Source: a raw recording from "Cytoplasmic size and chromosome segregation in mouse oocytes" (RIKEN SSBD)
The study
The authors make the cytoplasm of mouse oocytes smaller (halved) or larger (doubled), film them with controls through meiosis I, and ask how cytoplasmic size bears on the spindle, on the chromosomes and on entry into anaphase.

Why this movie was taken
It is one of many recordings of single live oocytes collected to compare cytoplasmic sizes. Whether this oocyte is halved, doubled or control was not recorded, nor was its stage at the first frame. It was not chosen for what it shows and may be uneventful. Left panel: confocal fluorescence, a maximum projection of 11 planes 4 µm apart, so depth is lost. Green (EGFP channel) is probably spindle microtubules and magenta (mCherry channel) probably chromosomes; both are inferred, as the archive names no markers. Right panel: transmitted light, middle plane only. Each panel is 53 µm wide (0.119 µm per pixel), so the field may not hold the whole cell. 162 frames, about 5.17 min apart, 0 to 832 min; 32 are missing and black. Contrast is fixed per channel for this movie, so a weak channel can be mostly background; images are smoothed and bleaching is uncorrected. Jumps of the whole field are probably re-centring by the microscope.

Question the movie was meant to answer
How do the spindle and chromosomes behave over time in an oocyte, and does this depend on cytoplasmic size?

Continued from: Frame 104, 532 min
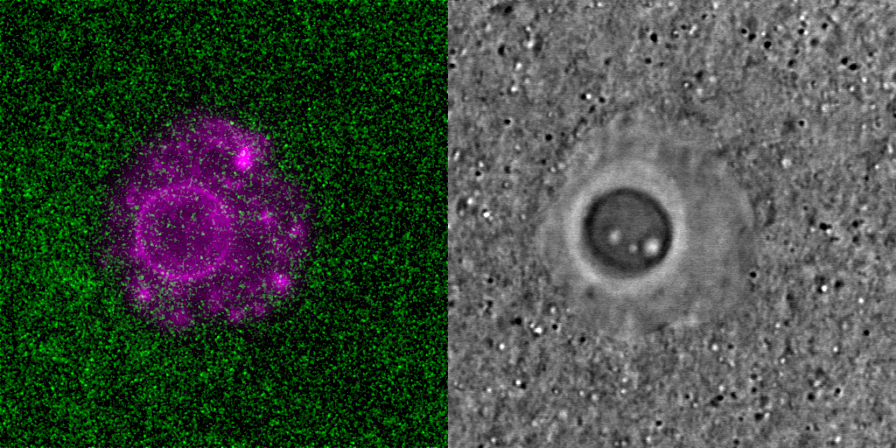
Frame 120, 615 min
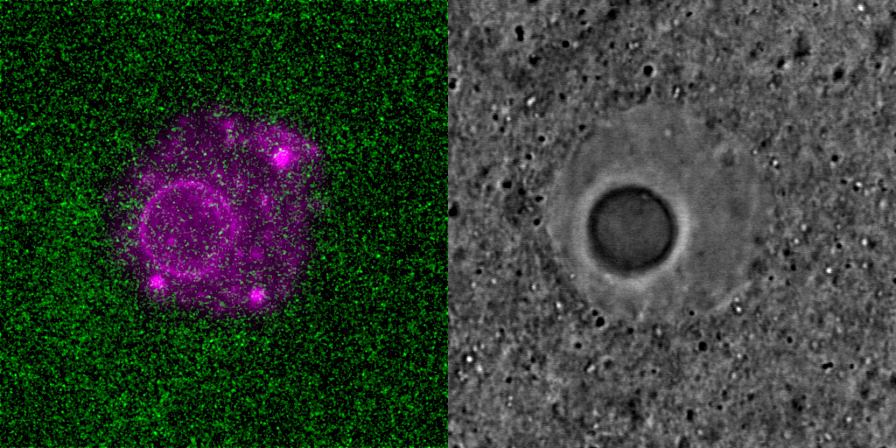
The oocyte is still in prophase arrest after more than ten hours: the chromosome marker stays confined, the nucleolus remains about 10.5 µm wide with its chromatin ring, and the probable microtubule marker shows no asters. The smooth, sharp envelope in the mid-plane at 548 min confirms that the soft outline at 532 min was defocus.

The nucleus keeps bulging. Its lobe stood out at 574–589 min and still projects now, while the mid-plane outline is nearly round, so it lies mostly at another depth. The lobe's chromatin focus moved from about 11 to 14 µm from the nucleolus centre, as the two opposite foci moved about 1.5 µm closer, suggesting deformation combined with tilting.

Inside the nucleolus, the inclusions seen at 532–548 min gave way to one larger body by 574 min, and none shows now. If these are vacuoles, they may have fused and later emptied, but nucleolar rotation or refocusing could equally hide them; their bright-to-dark switching is optical.

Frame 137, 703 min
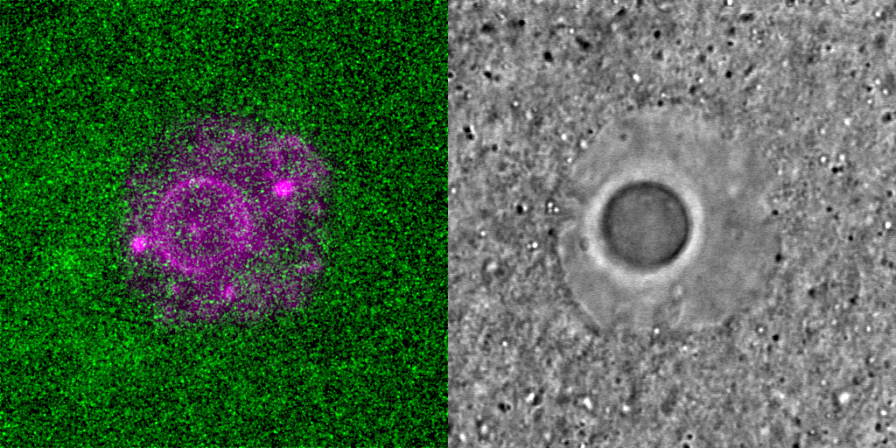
The oocyte is still in prophase arrest at 703 min: the nucleolus remains about 10.5 µm wide, the envelope still confines the chromosome marker, and the chromatin ring is as strong as at any time, about 1.7–1.8 times the nucleoplasm.

The nucleus is turning while it deforms. All three main peripheral foci moved in the same sense around the nucleolus, by roughly 10–15°, 25° and 45°. The focus beside the nucleolar rim made most of its move by 630 min, keeping its distance. The lobe's focus stayed about 14–16 µm from the nucleolus centre until 672 min, then came in to about 12 µm by 687, while the envelope still bulged past it. This again suggests that the bulge need not depend on that focus. The mid-plane outline is now notched where it was rounder before.

The probable microtubule marker is diffusely stronger beside the nucleolus-bearing side, more often so since about 630 min, perhaps renewed local assembly. Its field-wide rise at 703 min is optical: transmitted light and the chromosome signal rose together, as they did at 26–31 and 346–362 min, whereas the signal around the nucleus did not gain on distant cytoplasm. Without asters, neither shows breakdown beginning.

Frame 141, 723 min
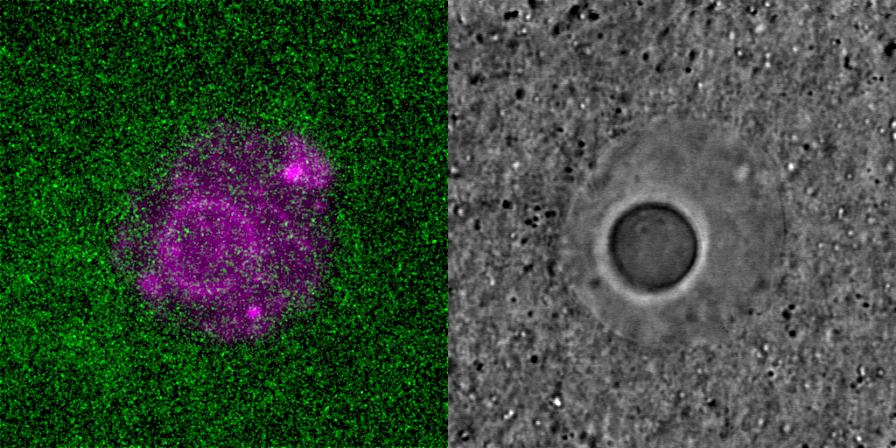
The oocyte is still in prophase arrest at 723 min, with the chromosome marker confined and the nucleolus about 10.5 µm wide inside its chromatin ring. Its nucleus has bulged again: the lobe's focus stayed roughly 9–11 µm from the nucleolus centre until 718 min, then reached about 13 µm within five minutes and now sits in a distinct, brighter lobe. The mid-plane outline has lost its 703-min notch and is nearly round, so the lobe lies mostly at another depth. The two other main foci moved about 1 µm or less from the nucleolus, favouring local deformation, perhaps with tilting.

The focus beside the nucleolus dimmed, though a dark body still marks its position in transmitted light, so heterochromatin has probably shifted depth, not dispersed.

The probable microtubule signal has weakened across the field as transmitted light darkened, supporting an illumination or optical cause for the 703-min rise. No asters have formed.

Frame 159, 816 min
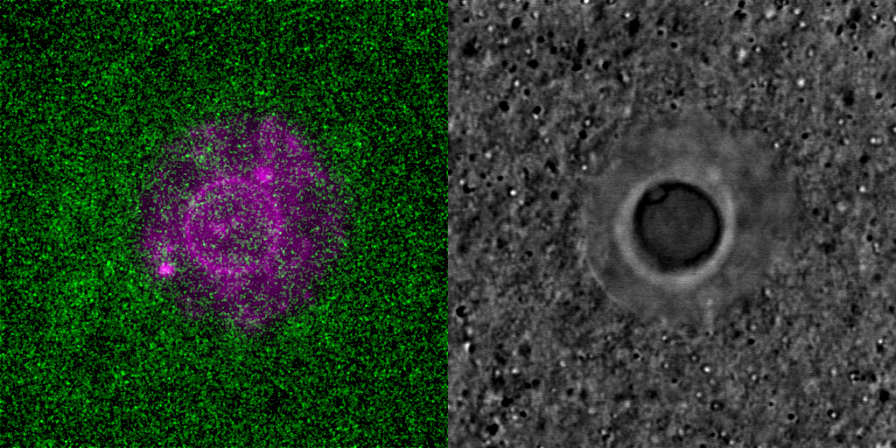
The oocyte is still in prophase arrest after more than 13 hours, but its nucleus has lost the distinct lobe. The lobe persisted until 770 min, then flattened by 785, leaving a nearly round nucleus about 25 µm across. The lobe's chromatin focus came inward from about 14 to 7 µm from the nucleolus centre, mostly by 785, and now lies near the nucleolar rim. At 770 the bulge still extended past it, again suggesting that outward force need not act through this heterochromatin. Envelope relaxation with tilting probably explains the change.

Another focus, still clear at 801 min, has faded; it also dimmed and recovered around 770–785, so depth change is likelier than dispersal. The nucleolus keeps its size and chromatin ring. A small inclusion now sits at its rim, which nucleolar turning, refocusing or new vacuole formation could produce.

The probable microtubule marker is gathering around the nucleus again. Its diffuse zone has risen from about 10% above distant cytoplasm at 723 min to 20% now, strongest on one side; the dimmer look at 816 min is shared by transmitted light and is optical. With the chromosome marker confined and no compact patches or asters, this is not yet breakdown, and spindle behaviour still cannot be assessed.

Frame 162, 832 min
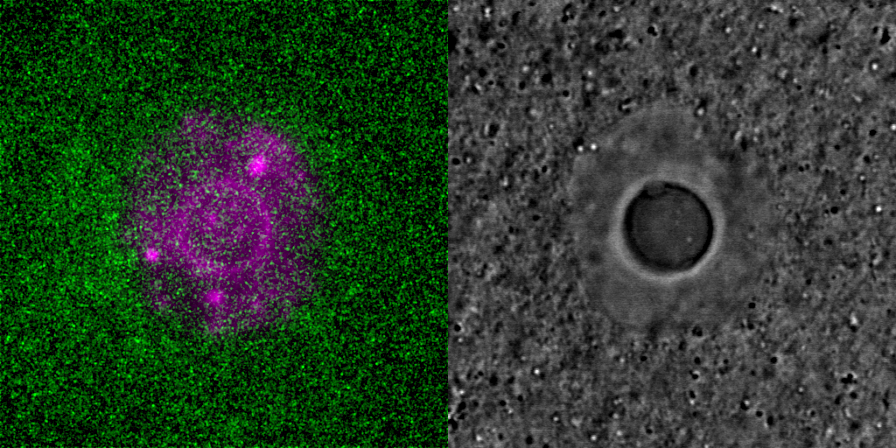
The oocyte ends the recording still in prophase arrest, with the chromosome marker confined to the nucleus and the nucleolus about 10.6 µm wide. The chromatin focus that had faded by 816 min is clear again at 832, about 8 µm from the nucleolus centre, supporting depth change over dispersal. The other two dimmed and recovered at different times, one at 822 and the other at 827 min, so the nucleus is probably still tilting or deforming. The focus that came inward with the lost lobe has moved back out by about 1.5 µm, but no distinct lobe has re-formed. The inclusion persists at the nucleolar rim, now flatter.

The probable microtubule marker around the nucleus stands about 20% above distant cytoplasm, more than at any time since the first two to three hours, but without asters. It could be an early approach to breakdown or another passing episode; the recording stops too soon to tell.

The chromatin never reached the compact arrangement of competent oocytes. Oocytes starting without that arrangement often break down late or not at all (PMC9527251, PMC8082495), so incompetence explains nearly 14 hours of arrest at least as well as sustained inhibition, especially as another oocyte filmed the same day broke down by about 83 min. Cdk1 activity was not measured. Because no spindle formed, this oocyte cannot show how cytoplasmic volume affects chromosome segregation.

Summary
A mouse oocyte waits in prophase I with its chromatin inside the germinal vesicle. Known work shows that Cdk1 activation ends this arrest, dissolving the envelope and allowing spindle assembly. This oocyte never took that step in 832 min: the envelope confined the probable chromosome marker throughout, and a nucleolus about 10.5 µm wide persisted within a chromatin ring. The probable microtubule marker gathered at the nucleus early, in patches that peaked at 41–52 min and had largely gone by about 60 min; the remaining diffuse zone faded over the next four hours, then rebuilt slowly from about 650 min to the end. No spindle formed. The field-wide brightenings at 26–31, 346–362 and 703–713 min were optical.

The chromatin changed slowly. The ring rose from about 1.45 to 1.7–1.8 times the nucleoplasm over ten hours, easing to about 1.65 at the end, and the nucleoplasm became grainier until about 500 min, but the large foci never all joined the nucleolus. Meanwhile the nucleus was restless: a lobe repeatedly bulged and receded, notably at 403–413, 491–532 and 723–785 min, and foci shifted unevenly, faded and recovered. Cytoskeletal forces on a pliable envelope, with nuclear tilting, probably explain this; in other mouse oocytes actin-driven stirring agitates the nucleus and microtubules damp it (PMC9424315).

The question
This movie does not answer the question. The nucleus stayed intact, as 0, 160, 367, 532 and 832 min show, so there was no spindle, alignment or anaphase to assess. Size can be bounded: in most frames cytoplasm fills all four corners of the field, so the cell is at least about 75 µm across. Three other oocytes of the study measure roughly 59, 72 and 72 µm. A halved oocyte is therefore unlikely, but control and doubled cannot be separated. Those three broke down within about 85 min, and one was apparently filmed alongside this cell, its brightness rising and falling in step. Shared medium would argue against inhibitor as the cause, but was not recorded. One arrested oocyte cannot link arrest to size.

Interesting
1. The oocyte probably lacked competence. It showed a chromatin ring together with diffuse chromatin and foci at the envelope, an intermediate configuration (PMC10380668), whereas the comparison oocytes began with compact chromatin. Its ring strengthened over hours, resembling the slow transition of immature oocytes in culture (PMC9527251). I am moderately confident, since marker loading could mimic some of this. DNA staining and a transcription assay on similar arrested oocytes would test it.

2. Microtubule signal gathered on one flank just as the envelope was indented there (41 min), and both had lessened by 52–57 min. Microtubules may have pressed the envelope, or an aborted step towards breakdown may have occurred. Confidence is low because the signal was weak and the markers inferred. Pericentrin labelling, nocodazole and a Cdk1 activity sensor would separate these.

3. The lobe sometimes extended well past its chromatin focus (522, 687, 770 min), so the envelope may yield without pulling through that heterochromatin. Deformation is fairly certain, its cause uncertain. Finer z-stacks with a lamin marker, plus separate actin and microtubule inhibition, would test this.

